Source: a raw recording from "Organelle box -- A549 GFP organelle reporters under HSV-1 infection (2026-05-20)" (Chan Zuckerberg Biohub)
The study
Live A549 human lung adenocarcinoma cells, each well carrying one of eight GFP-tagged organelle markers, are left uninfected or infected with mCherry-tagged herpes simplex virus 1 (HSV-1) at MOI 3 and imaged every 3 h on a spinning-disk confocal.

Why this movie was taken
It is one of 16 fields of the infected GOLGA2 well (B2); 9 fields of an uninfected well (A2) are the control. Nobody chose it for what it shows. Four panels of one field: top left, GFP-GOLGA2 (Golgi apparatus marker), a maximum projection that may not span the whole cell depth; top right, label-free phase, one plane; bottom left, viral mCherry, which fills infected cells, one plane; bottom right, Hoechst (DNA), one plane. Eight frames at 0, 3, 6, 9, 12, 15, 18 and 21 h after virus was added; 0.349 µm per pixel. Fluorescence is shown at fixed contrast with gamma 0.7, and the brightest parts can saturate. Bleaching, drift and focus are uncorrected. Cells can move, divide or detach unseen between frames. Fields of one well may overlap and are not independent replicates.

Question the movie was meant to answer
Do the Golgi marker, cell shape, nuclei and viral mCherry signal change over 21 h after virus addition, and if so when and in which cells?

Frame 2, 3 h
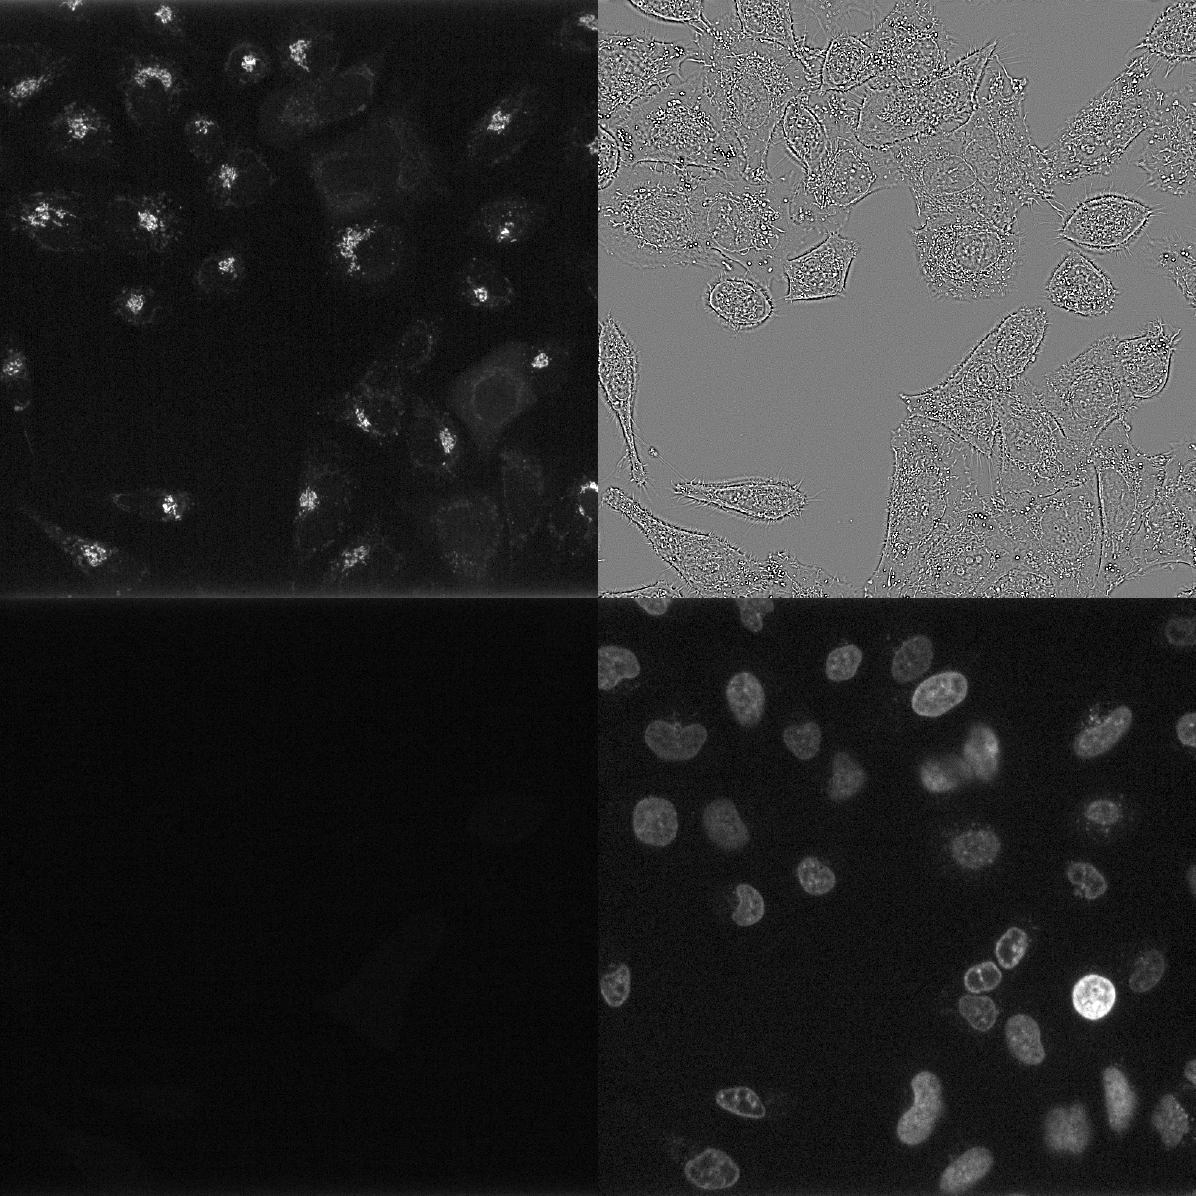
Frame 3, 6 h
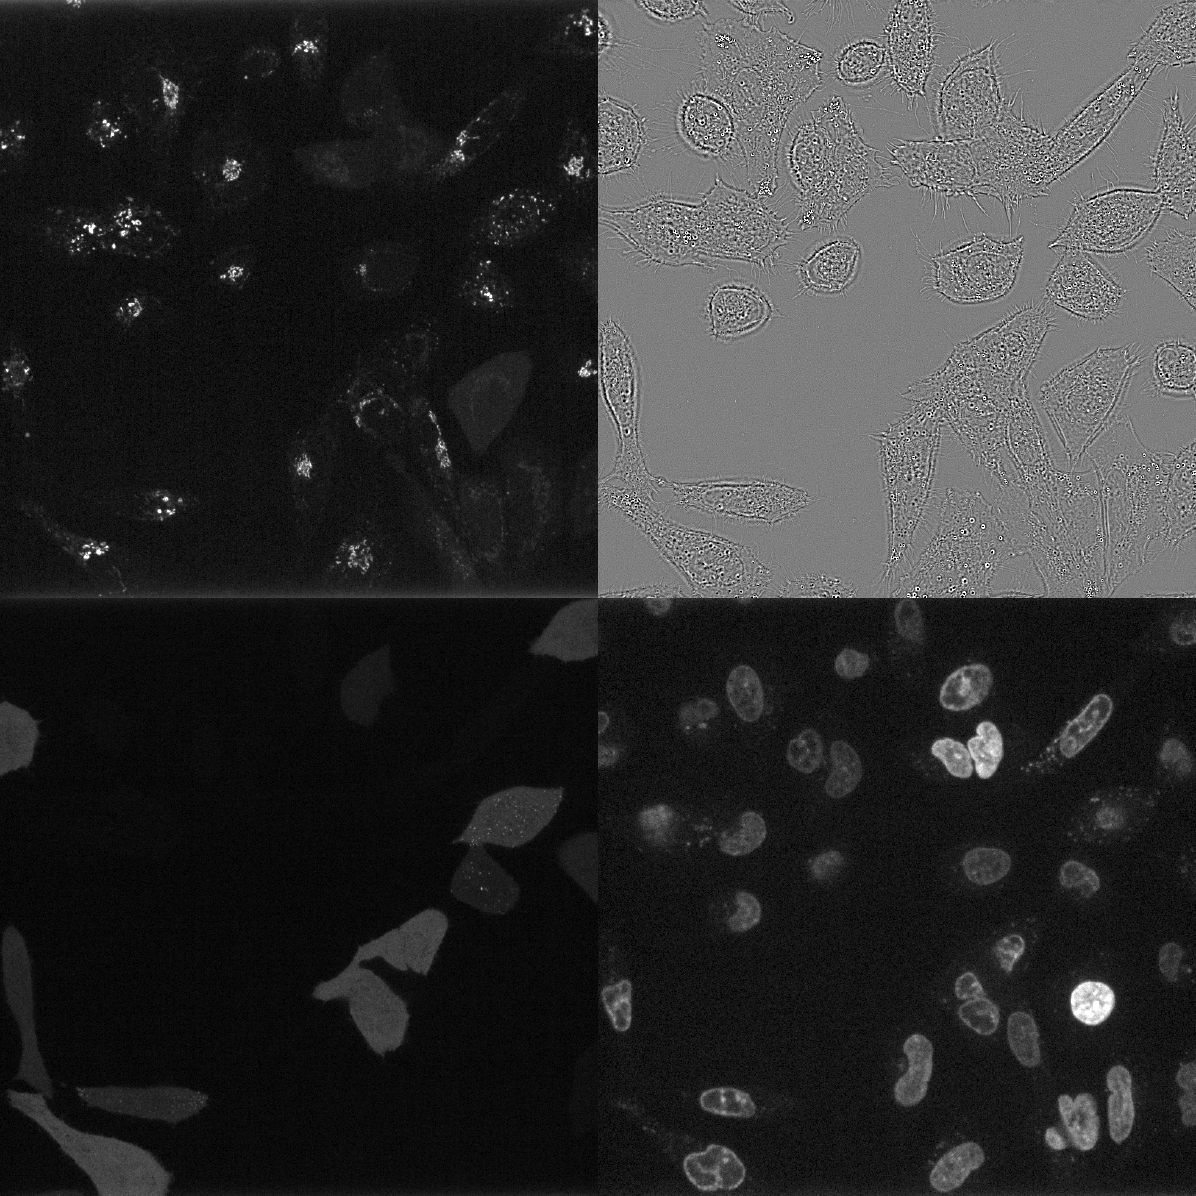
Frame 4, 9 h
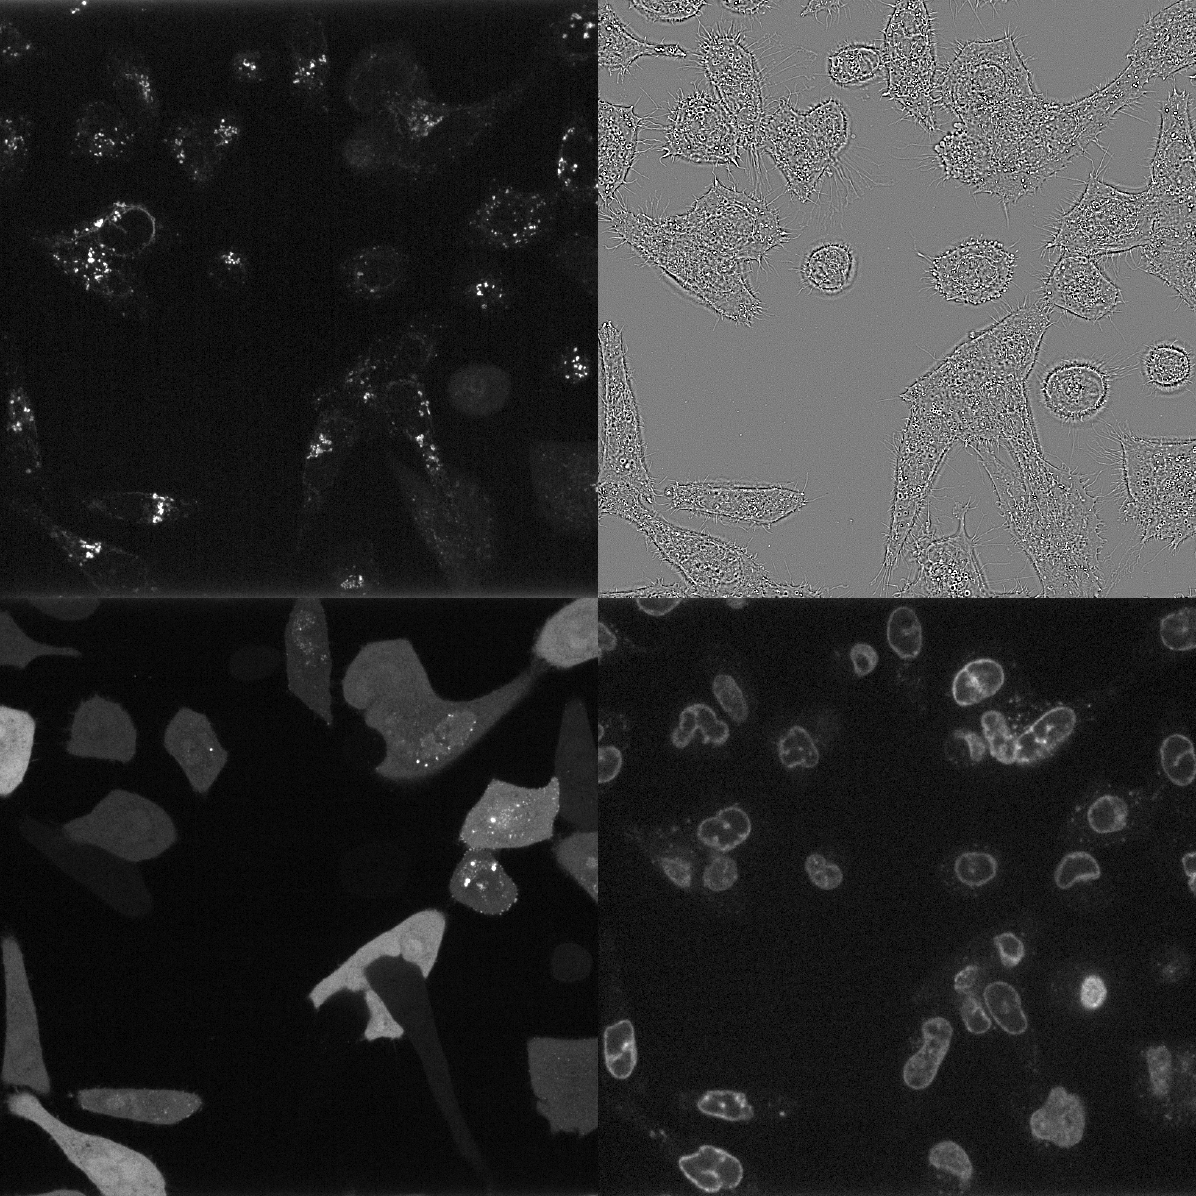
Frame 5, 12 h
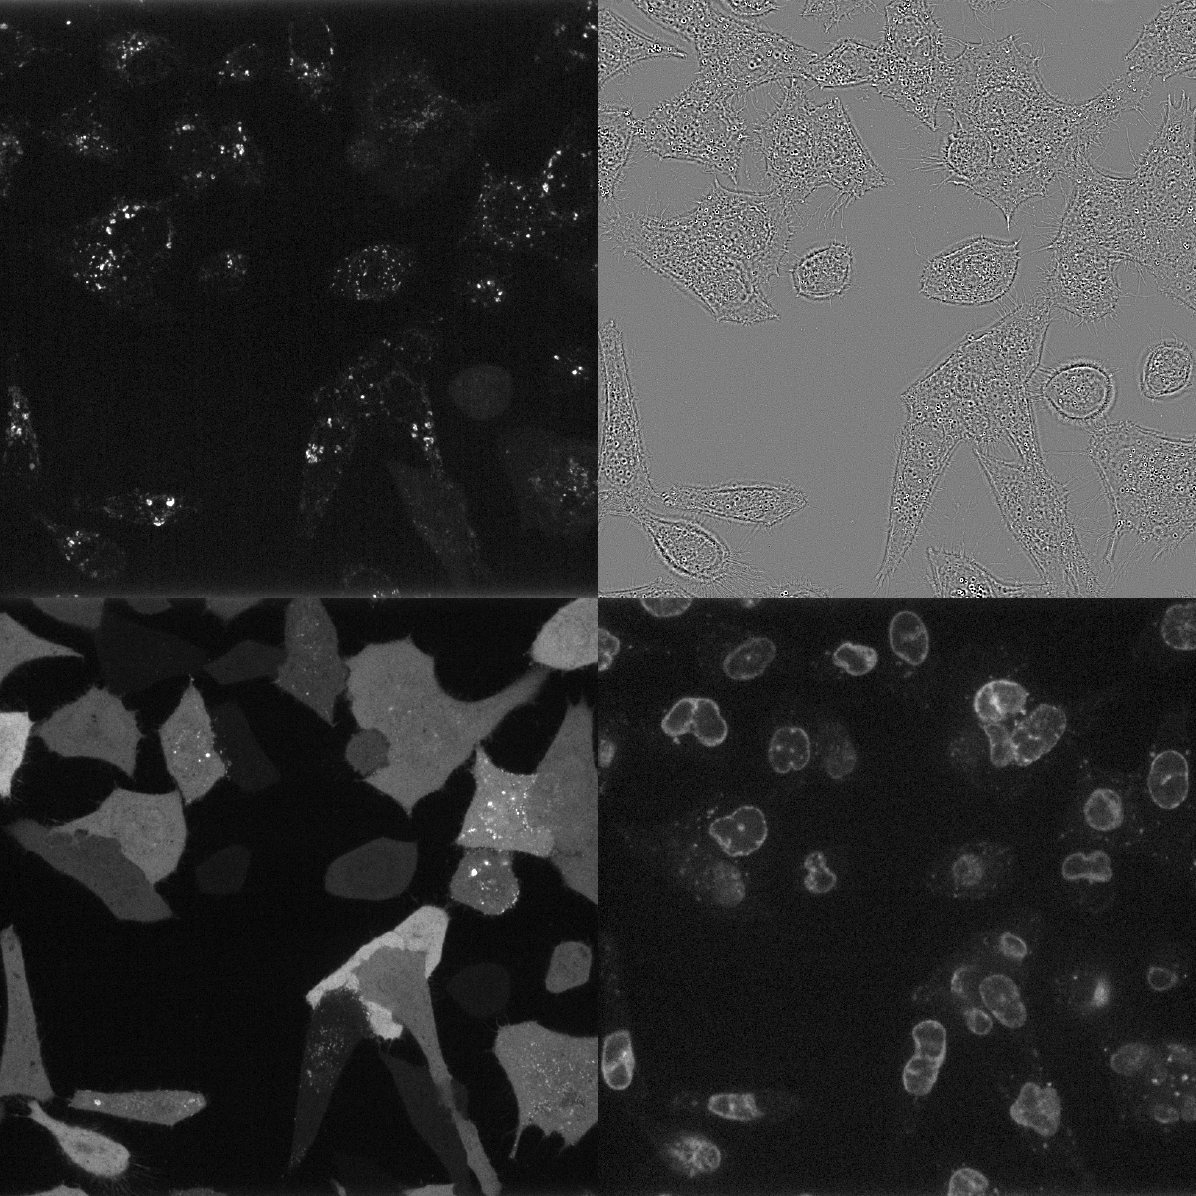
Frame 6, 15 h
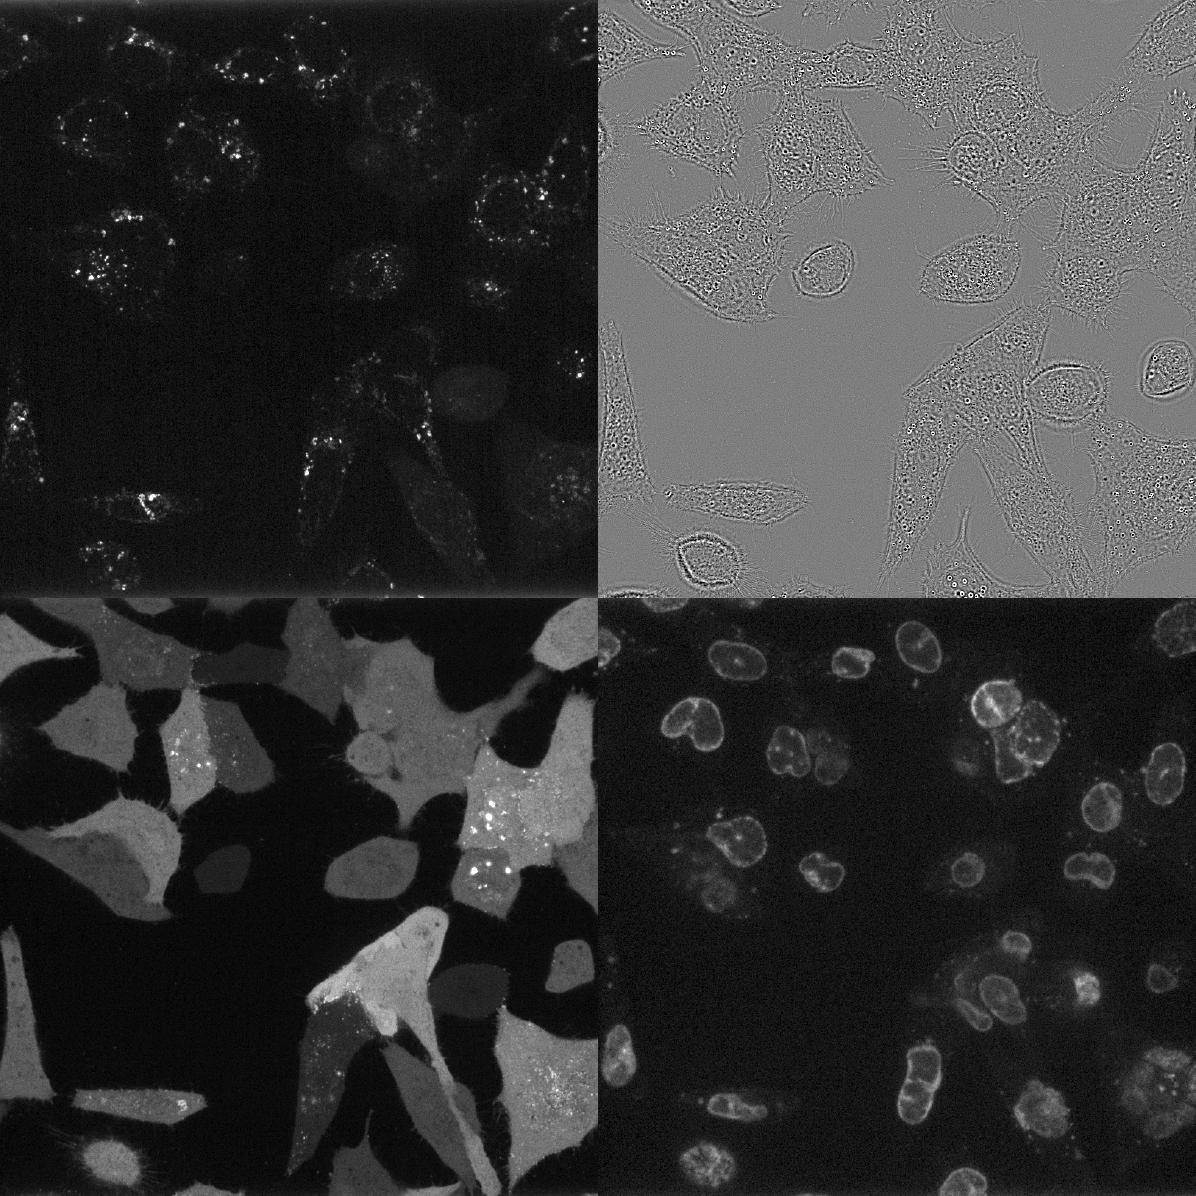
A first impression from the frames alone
The Golgi marker collapses before viral reporter is detectable. Frames: the large GOLGA2 crescent is nearly gone at 6 h while mCherry is at background; mCherry is barely visible at 9 h, dim at 12 h and strong only by 15-21 h, when GOLGA2 is in puncta. Knowledge: Golgi dispersal is usually described as a late HSV-1 effect. Inference: an entry, immediate-early or paracrine signal may unlink the ribbon before much tagged protein accumulates, or mCherry maturation may lag. The left pair, with fragmented Golgi at near-background mCherry at 6 h, weakly supports this.

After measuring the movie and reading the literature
Golgi marker dims before virus reporter appears
In one herpes-infected cell (and one similar neighbour) the visible Golgi label shrank to a small remnant as the cell contracted, before the virus's red reporter could be measured, but scattering of the Golgi generally rose along with the reporter and the early dimming may partly be an imaging-depth effect.

What could not be tested comes first: these movies lack full-depth GFP stacks, an early viral reporter and inactivated virus, and each condition is one well. Cause and mechanism are therefore inferred.

The observation holds. In the isolated central cell GFP-GOLGA2 falls from 70k to 16k between 3 and 6 h, and bright pixels from 931 to 162, while mCherry stays at its 0 h level; the reporter is just measurable at 9 h and strong by 15 h. Other cells at 6 h keep bright Golgi, excluding bleaching or a field-wide focus jump, and the nucleus is in focus and in interphase.

The cell also contracts, from about 1330 to 554 um2 over 0-6 h by hand tracing. A second cell rounds up, falls to 8% of its Golgi signal at 6 h, then shows a cluster again at 9 h as mCherry appears. Such loss is rare: 2 clear and 2 partial cases of 37 tracked reporter-negative cells, against 0 of 31 controls, which is not significant (p=0.12). The partial cases lie in two of three other infected fields.

The broader claim, that dispersal precedes viral protein, is not supported. Fragmented Golgi occurs in 8 of 68 cells below reporter detection, like controls (6 of 93, p=0.27), and in 47 of 105 with clear mCherry; the trend holds in all four fields. A minority could still fragment early. The left pair sits at the detection limit.

Golgi signal falls with nuclear area equally in infected and control cells (rho 0.48 in both), so changing shape dims this marker without virus. My reading is an infected cell still below reporter detection, whose contraction lowers the visible Golgi signal before true scattering. Several measurements cut against it. Compaction alone should brighten the remnant, yet its peak fell from 250 to 130. GFP loss does not follow nuclear sharpness, against plain defocus. The Hoechst rim, sharp at 9 h, shows no early rise across reporter-negative cells. The modest well-wide loss (0.79 against 0.90, p=0.011) treats cells of one well as independent.

The maximum projection could have produced part of this: Golgi stacked in depth is collapsed to its brightest plane, and membrane outside the range is lost. Three-hour gaps hide the order of events, and averaging mCherry over a cell leaves a detection floor.

No paper accompanies the data. PMC7948757 already reports Golgi compaction through early stages before late fragmentation; PMC5572415 found fragmentation only in viral-protein-positive neurons. What remains new is near loss of visible GOLGA2 in two tracked cells, which the archive's full stacks could test.

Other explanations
1. Entry or immediate-early signal unlinks the ribbon before reporter (first reader). For: loss precedes reporter in the two clear cells. Against: remnants are clustered or few; fragmented Golgi (largest piece under half) in 8 of 68 reporter-negative cells at 6-9 h, not different from controls (6 of 93, Fisher p=0.27), but 47 of 105 with mCherry 5 or more; rho mCherry to largest piece -0.54 overall and -0.37 to -0.61 in each of four fields. Not excluded for a minority: 8 of 68 are fragmented below detection. About 12%.
2. Purely optical, Golgi intact outside the projected depth. For: contraction; the second cell regains a cluster; shape dependence also in controls. Against: the central cell's returning signal is puncta; nucleus in focus; no link to nuclear sharpness. About 20%.
3. Ordinary variation or tracking. Controls 0 of 31 at 3-6 h, and 3 of 252 transitions over 21 h by the same automatic threshold; those inspected were segmentation or linking errors. But 4 of 37 against 0 of 31 is not significant. About 6%.
4. Handling or paracrine effect in the infected well: not testable with one well each. About 2%.

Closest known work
Nearest: PMC7948757 (opened). HSV-1 eYFP-ICP0/gC-mCherry in human fibroblasts, MOI 3: 'continuous compaction' of Golgi area from stage 1 to 3 (Fig. 3A), fragmentation at stage 4, rounding in stages 3-4. Same: Golgi shrinks before it fragments, asynchronously between cells. Differs: fixed cells for area, 58K marker, an immediate-early reporter already on in every stage, other cell type. Left as new here: near loss of visible GOLGA2 in two tracked A549 cells below this reporter's detection limit.
PMC5572415 (opened): neurons, MOI 10; Src and dynamin 2 phosphorylation up at 4 h, Golgi fragmented at 8 h in over 60% of infected neurons and only in ICP8-positive ones. Differs: fixed neurons.
PMC6992570 (opened): GM130 falls from 24 h with fragmentation in endothelial cells. Same protein, much later.
PMC6127727 (opened): loss of adhesion disorganises the Golgi within minutes in uninfected fibroblasts. Supports a shape or adhesion route; no virus.
Campadelli 1993 and Avitabile 1995 are cited there; not opened.

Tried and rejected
Automatic phase footprint failed because neighbours merged; replaced by one hand tracing per frame, without repeats. Nuclear area was used as a population proxy for rounding, which is indirect. False tracking hits (B_2_13 at x~217, y~70; B_2_2 at x~70, y~514) rejected by eye on the gallery, not blind. Focus test by nuclear sharpness: no correlation. Rim/core as an early infection mark: no group rise. Fragment count is a poor measure here: 8 or more pieces in 6 of 68 reporter-negative cells but 30 of 93 controls, opposite in direction to infected fragmentation, because faint peripheral Golgi in brighter controls crosses the threshold (inference).

